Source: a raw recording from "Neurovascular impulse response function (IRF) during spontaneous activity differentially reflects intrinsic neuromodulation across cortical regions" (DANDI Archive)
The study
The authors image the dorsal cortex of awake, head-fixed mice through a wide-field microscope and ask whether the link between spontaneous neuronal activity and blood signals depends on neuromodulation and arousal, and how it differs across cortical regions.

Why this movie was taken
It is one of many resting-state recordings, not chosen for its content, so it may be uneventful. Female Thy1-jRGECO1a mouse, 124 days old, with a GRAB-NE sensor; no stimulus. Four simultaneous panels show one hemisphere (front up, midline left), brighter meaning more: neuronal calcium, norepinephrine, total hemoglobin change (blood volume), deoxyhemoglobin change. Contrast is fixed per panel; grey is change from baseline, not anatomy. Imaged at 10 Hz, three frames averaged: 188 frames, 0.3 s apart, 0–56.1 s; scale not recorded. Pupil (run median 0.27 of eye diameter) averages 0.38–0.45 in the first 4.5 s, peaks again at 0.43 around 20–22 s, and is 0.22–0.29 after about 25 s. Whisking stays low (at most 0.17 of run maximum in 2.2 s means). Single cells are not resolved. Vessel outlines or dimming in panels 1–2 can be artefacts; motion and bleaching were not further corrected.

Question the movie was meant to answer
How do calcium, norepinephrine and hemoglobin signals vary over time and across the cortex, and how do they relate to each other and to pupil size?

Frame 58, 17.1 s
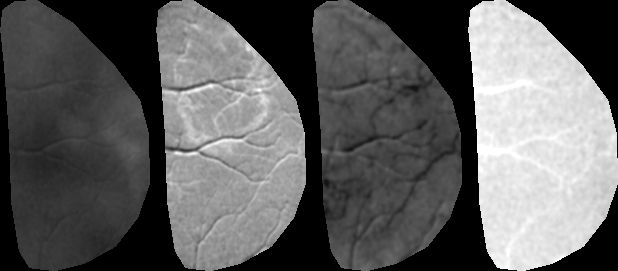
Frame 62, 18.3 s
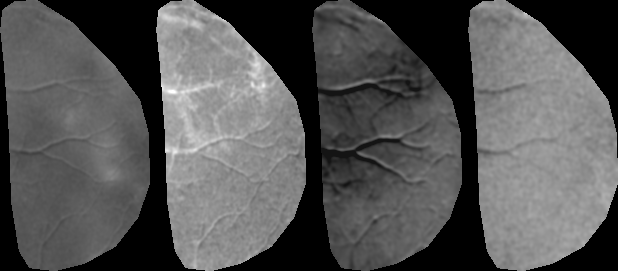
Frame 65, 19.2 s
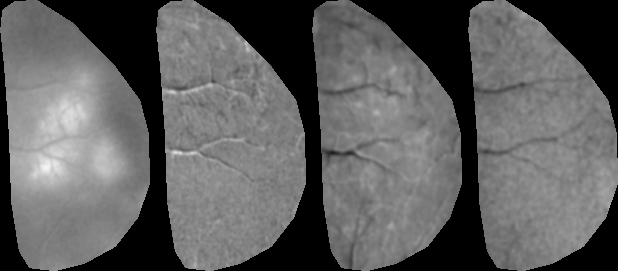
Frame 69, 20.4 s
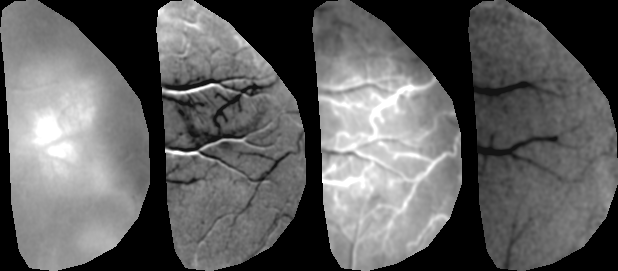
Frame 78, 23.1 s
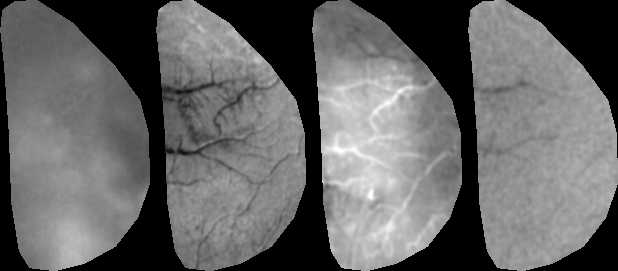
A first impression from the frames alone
Widespread cortical recruitments repeatedly end a deoxygenated period, as if low oxygen, a breath or a sigh were linked to micro-arousal. Seen: deoxyhemoglobin is high in tissue and veins at 17.1-17.4, 31.5, 35.1-36.6 and 43.2-44.7 s. In each case the next widespread calcium rise (18.3, 31.8, 38.4, 46.2 s) comes with a sudden fall in deoxyhemoglobin; at 18.3 and 38.4 s, part of the fall came earlier. The notes describe each episode but not this order as a repeating sequence. Inference: a breathing pause or shallow breathing followed by a deep breath and brief arousal could give desaturation first, then recruitment, a drop in venous volume and reoxygenation together. Falling local activity followed by chance recovery would also fit. Counterexample: deoxygenation at 48.6 s leads to no recruitment within about 3 s.

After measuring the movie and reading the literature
Does low brain oxygen precede cortical activity bursts?
In one clip from a resting mouse, four of four listed bursts of widespread cortical activity began within about a third of a second of a cortex-wide fall in deoxygenated blood, but blood beforehand was not clearly more deoxygenated than in other quiet moments, and breathing, the suggested cause, was not recorded.

The first reader proposed that recruitments end a spell of high deoxyhemoglobin, as if low oxygen, a breath or a sigh were tied to brief arousal. The test this needs, breathing alongside the images, cannot be run: no respiration was recorded and 0.3 s frames alias likely mouse breathing rates.

Part of the observation is real. At 4 of 4 listed transitions deoxyhemoglobin falls 1.3 to 2.3 uM within one to three frames, together with the calcium rise. Six of eight fast falls accompany a calcium rise, against 1.75 by chance. The fall covers every pixel, is strongest along midline and veins, and does not follow the calcium map. Across six onsets the order varies: same frame in three, calcium first in one, deoxyhemoglobin first in two. Averaging hides any lag under 0.3 s.

The claimed earlier state is not established. Across five onsets, prior deoxyhemoglobin is close to that at equally low calcium (z 0.77 vs 0.66, p=0.17) and borderline against any quiet moment (p=0.077; p=0.048 to 0.29 over thresholds and nulls). At 31.5 s it was unremarkable. None of five other movies shows an excess over quiet moments, and 16 pooled onsets give p about 0.3. In the same mouse's other clip, 0 of 8 comparable falls come with a recruitment.

Some measurements go against this negative reading. Six of 8 evaluable peaks here, and 6 of 7 in one other movie, were followed by an onset within 3 s, above chance (p=0.021 and 0.037). Because a peak is defined by the fall after it, that may only restate the coincidence. Two of 5 onsets had deoxyhemoglobin about 1 SD above a calcium-based model. Five or six onsets cannot exclude a modest effect.

Motion may add to dips in vein volume but tracks deoxyhemoglobin steps weakly. Small calcium spots leave no local mark; one larger spot at 31.5 s gave an ambiguous local change, so leakage is unlikely but not excluded.

My reading, an inference at about 60%, is that state changes engage cortex and a systemic or vascular oxygenation change together. Nearest known work, PMC6893036, shows breathing driving cortical oxygenation in awake mice; PMC5005379 shows the proposed order in human apnea; PMC11209646 reports zero-lag arousal coupling. What remains new is only the near-simultaneous start in one clip. The dataset record does not describe it; the paper itself was not found. Full runs with calcium-matched controls and recorded respiration would decide.

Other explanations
1) Breath or sigh with micro-arousal (about 20%; a preceding pause or low oxygen as the trigger about 8% within it). For: global, venous-weighted, fast HbR fall; HbT falls in midline veins at 18.3, 31.8 and 46.5 s while HbO rises; HbR first at 2 of 6 onsets; respiration drives cortical oxygenation in mice. Against: pre-onset HbR not clearly above quiet; same-mouse falls without recruitment (8 of 8); no repeated stop in vessel-edge motion before onsets, though that motion is not shown to be breathing. The decisive test, a breathing record, cannot be run.
2) Movement or focus shift at onset (about 10% as main cause, likelier as contributor). For: vessel relief in panels 2-3 and an HbT dip at 18.3 and 31.8 s. Against: HbR stays low for seconds; motion oscillates all through; weak correlation.
3) Calcium fluorescence leaking into the HbR reflectance (about 5%). For: zero lag. Against: isolated spots of +2.6 to +3.5% at 8.4-11.1 s give no clear local HbR drop; step maps do not match. A larger spot at 31.5 s (+5.6%) had local HbR -0.17, then +0.49 when it vanished at 31.8 s: this single event goes the other way and keeps crosstalk or a local response open.
4) Ordinary neurovascular coupling alone (about 5%). Against: no delay at the large onsets, no local match; for: HbR lags calcium by 0.8 s in rec_16124003, so it does operate in this dataset.

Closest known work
NEAREST, PMC6893036 (opened in passages): awake head-fixed mice; cortical oxygenation follows respiration at rest and in locomotion, even with neural activity blocked. Same: global oxygenation change beyond local vasodilation. Differs: breathing measured; no calcium recruitments; at rest gamma power went with LOWER oxygenation at near-zero lag, opposite to this clip. What is left as new: only the near-simultaneous start of widespread calcium recruitment and global HbR fall in one clip, without a consistent repeat.
PMC5005379 (opened in passages): human sleep apnea, deoxyhemoglobin rises in the respiratory event and reverses when cortical arousal starts. Same: the order the reader proposed. Differs: patients asleep, measured respiratory events.
PMC11209646 (opened in passages): awake mice, global voltage and hemodynamic signals correlate with arousal at 0 s. Differs: total hemoglobin, voltage, no pre-event test.
PMC7758068 (abstract only): sleep in head-fixed mice gives larger blood-volume swings. Differs: no oxygenation-then-recruitment test.
PMC11580776 (abstract only): respiration and pupil-linked arousal covary in humans; no cortical imaging.
PMC11177117 (opened in passages): probable rig; technical.

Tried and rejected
Vein-edge motion projection: ongoing oscillation, no repeated pause before onsets. Reading breathing from motion components: peaks near 0.5-1 Hz in all movies, not identifiable as breathing. First onset detection mixed in events inside active bouts; redone with quiet-start onsets and three thresholds. Circular-shift null was significant but confounded by active bouts; quiet-matched nulls preferred. PROCESSING: three 10 Hz frames averaged to 0.3 s hide lags below that, can make a short-lag sequence look simultaneous, and alias breathing; they would not create a high HbR several seconds earlier. The excerpt was taken where pupil varies most, favouring state changes, and HbR is relative to an unknown baseline, so 'deoxygenated' is not hypoxia. Unknown author filtering could smear onsets; high/low HbR power was close to HbT in main (0.0097 vs 0.0121) but lower in some others (0.0031 vs 0.0136 in 040).

